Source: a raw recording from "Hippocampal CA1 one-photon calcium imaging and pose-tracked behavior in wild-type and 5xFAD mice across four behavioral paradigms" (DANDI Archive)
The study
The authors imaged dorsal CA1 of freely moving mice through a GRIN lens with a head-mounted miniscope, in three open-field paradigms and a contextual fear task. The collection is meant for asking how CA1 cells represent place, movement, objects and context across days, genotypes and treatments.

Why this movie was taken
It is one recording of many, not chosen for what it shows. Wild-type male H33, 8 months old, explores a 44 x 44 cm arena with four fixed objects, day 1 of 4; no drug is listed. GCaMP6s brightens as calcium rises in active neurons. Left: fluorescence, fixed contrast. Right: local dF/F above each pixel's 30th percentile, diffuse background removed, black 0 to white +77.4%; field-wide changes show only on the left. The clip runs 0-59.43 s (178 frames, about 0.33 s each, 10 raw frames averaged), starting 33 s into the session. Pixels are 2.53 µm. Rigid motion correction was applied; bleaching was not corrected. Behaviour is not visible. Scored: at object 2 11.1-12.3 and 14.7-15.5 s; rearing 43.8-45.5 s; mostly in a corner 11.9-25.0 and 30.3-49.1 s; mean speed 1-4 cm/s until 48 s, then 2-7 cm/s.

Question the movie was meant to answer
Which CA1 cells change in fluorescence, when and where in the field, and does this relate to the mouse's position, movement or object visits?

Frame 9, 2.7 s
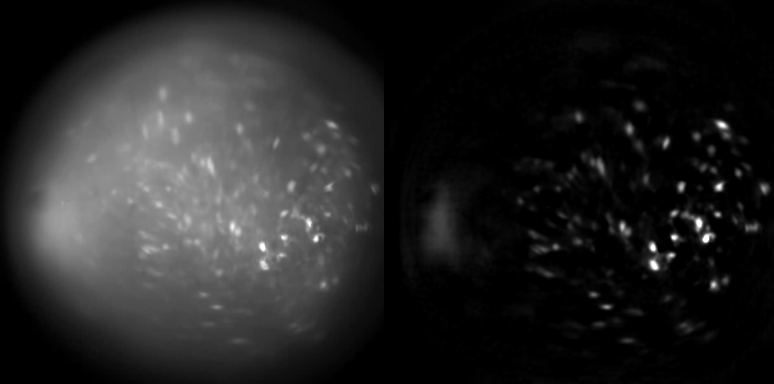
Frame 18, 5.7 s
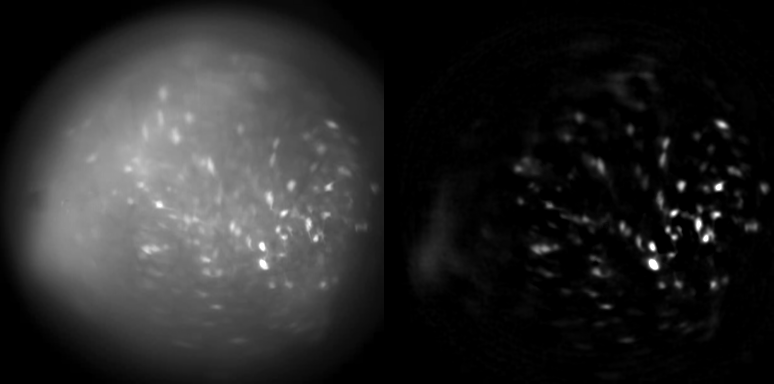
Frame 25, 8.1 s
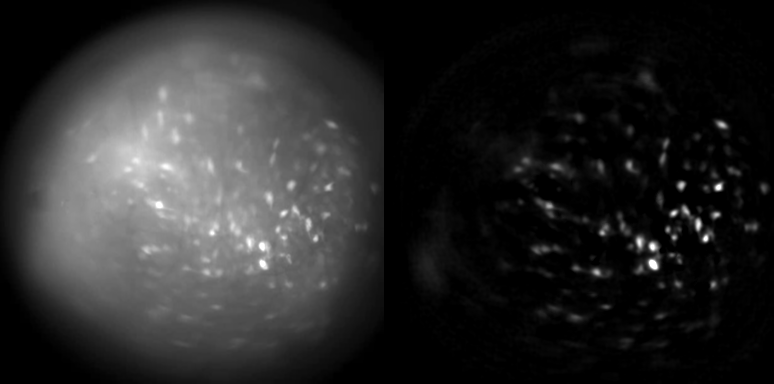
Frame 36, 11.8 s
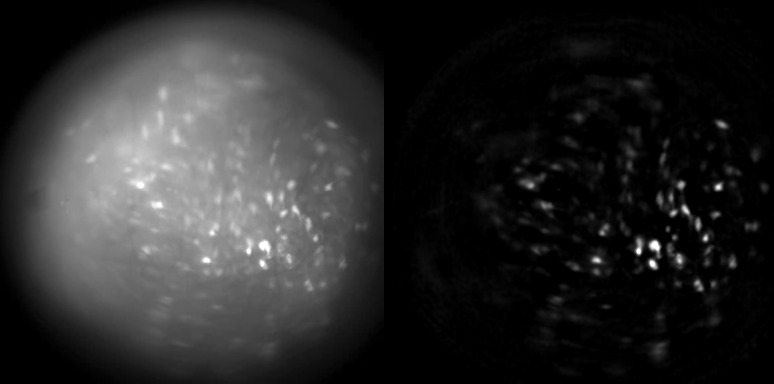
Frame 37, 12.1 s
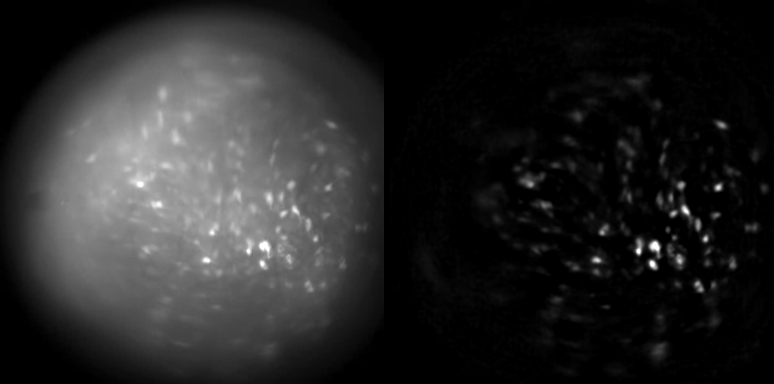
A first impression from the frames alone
Diffuse signal follows speed by roughly two seconds while burst onset rate does not. Seen and measured earlier: diffuse fluorescence rises at 3-8, 25-28 and 50-56 s with faster movement; the rank correlation is 0.64, and 0.80 with speed 2 s earlier, while new bursts keep about the same rate. The same sign appeared in four other recordings. Inference: the lag is itself informative. Indicator kinetics and summed decay could create some lag, but a slow glial or vascular response would too, and purely mechanical movement should have little lag. The rapid 6% drop near 12.1 s is probably a different, faster component.

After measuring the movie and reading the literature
Background glow trails speed; sensor decay could suffice
In six one-minute recordings from five mice, the diffuse glow of the hippocampus was brightest about two seconds after faster movement; a calcium sensor that fades slowly could produce this lag with no added delay, so the lag does not by itself reveal a glial or blood-vessel response, though it does not exclude one.

What cannot be tested comes first: these movies have no calcium-insensitive channel and no cell-type label, so the source of the diffuse glow is unknown.

What is seen is a glow over CA1 that brightens when the mouse moves faster and fades over several seconds. In the main movie it varies by 35% and correlates with speed at 0.65, or 0.83 with speed 2 s earlier. The sign is positive and the 2-s bin is best in six of six recordings (five mice), weakly in a nearly immobile one. The lag excess is statistically clear in only two of six. Circularly shifted speed never fits as well (0 of 29 in each), although another recording's speed beats H33 day 4's own. The main movie leans on its last bout: without it R2 falls from 0.88 to 0.47.

Does the lag call for a slow process? Not by itself. In five moving recordings pooled, speed passed through a 3-s decay with no delay fits best (R2 0.49); a pure delay gives 0.33. Delay 0 survives leaving out each recording, and imposed delays of 1-2 s are recovered in simulations that include rounded, binned speed. Isolated bursts in the same movies decay in 3.2-7.7 s, similar to the diffuse decay in four of six. In H08 and H33 day 4 the glow is faster than the cells, and the somatic decay fits worse there.

But decay is a sufficient cause, not a proven one. A smooth response peaking at 1-2 s fits almost as well (0.45-0.47), so a moderately slow vascular or glial response remains possible; peaks at 3-4 s fit worse. A deconvolution that had seemed to confirm zero lag failed its control and is withdrawn. The lag thus does not discriminate between these sources, as the first reader had hoped.

Resolved burst onsets are lower in fast bins in five of six recordings, but with a 2-s lag they are higher in three of six, clearly so in H23. The glow is not simply the sum of detected bursts. Neuropil or out-of-focus neurons are a plausible source (inference), as argued for striatal microendoscopy; in cortex, neurons follow locomotion almost at once and astrocytes lag by seconds.

A 6.3% field-wide drop within one 0.33-s frame at 12.1 s is too fast for this decay, and the left edge has its own glow. Slow focus or posture change is not excluded.

The dataset record does not mention the effect in what I read, and no paper was found. Ten keyword searches of open papers found no speed-to-background time course for CA1, a limited search.

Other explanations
1. Slow glial calcium. For: CAG is not neuron-specific (established knowledge); kernels peaking at 1-2 s fit almost as well. Against: astrocytes in cortex lag locomotion by several seconds (PMC10278990), whereas kernels peaking at 3-4 s fit worse (pooled R2 0.36, 0.27) and a dead time of 1-2 s would have been recovered. In the main movie alone a 3-s peak fits well (0.85). 0.1.

2. Vascular/haemodynamic. For: field-wide; a 1-2 s peak is allowed by the fits. Against: added blood should absorb light and darken the field, whereas it brightens with movement (inference). 0.1.

3. Mechanical: focus, pressure, lens movement. For: fast field-wide drops and a separate left-edge glow. Against: residual shift is at most 0.5 px and its changes do not follow speed (rho -0.22 to 0.05), though frames were already motion-corrected, so this is a weak test; tile slopes differ (5-95% 0.51-1.50 in main), unlike one common gain. Main-movie x shift correlates 0.41 with the diffuse signal. Slow focus or posture change is untested. 0.15.

4. Bleaching or shared trend. Effect survives with and without a linear term. 0.05.

5. Chance from few bouts. The main movie has about three bouts and leans on the last; circular shifts fail in 6 of 6, but borrowed speed weakens H39 and H33 day 4 taken alone. 0.05 for the pooled speed link.

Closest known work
Nearest: PMC6338468 (passages opened), GRIN-lens GCaMP6s in freely moving mice, striatal cholinergic interneurons. Same: field-wide neuropil signal in a one-photon microendoscope, read as collective spiking in processes. Left as new: CA1, the link to speed, and a speed-to-background time course.

PMC10278990 (passages opened): cortex, head-fixed; neuronal calcium rises almost at once with locomotion, astrocytes lag by several seconds. Same: the neuron/glia timing question. Differs: cortex, resolved cells.

PMC10641898 (passages opened): CA1 wide-field GCaMP6f with locomotion; background is subtracted from each cell; no background-speed analysis in the passages read.

PMC8387150 (passages opened): CA3 two-photon; larger, prolonged transients during running. Differs: resolved somata, CA3.

PMC12509495 (passages opened): septo-hippocampal cholinergic photometry codes log speed at subsecond scale; a possible upstream drive.

PMC8775446 (passages opened): CA1 miniscope free exploration; cell events only in the passages read.

PMC12219470 (passages opened): dual-channel miniscope, GCaMP with dTomato in CA1, the type of control needed; no speed-background result in the passages read.

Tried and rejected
- Pure-delay model: worse (0.33 vs 0.49).
- Deconvolution with soma decay as proof of zero lag: failed its control, withdrawn.
- Smooth kernels peaking at 1-2 s: could not be rejected; peaks at 3-4 s fit worse pooled.
- Raw lag difference as evidence: bootstrap includes 0 in 4 of 6.
- Image shift changes as cause: no link to speed.
- One illumination gain: tile slopes are unequal.
- Diffuse signal as sum of resolved bursts: rho -0.23 in main, -0.40 to 0.45 elsewhere.
- Defocus at 12.1 s: contrast over mean did not fall (0.0429 to 0.0447).
- Averaging: frames average 0.33 s, too short to make a 2-s lag; 2-s speed means and rounding did not create a delay in simulation. One-minute excerpts limit the number of bouts and cannot be remedied here.

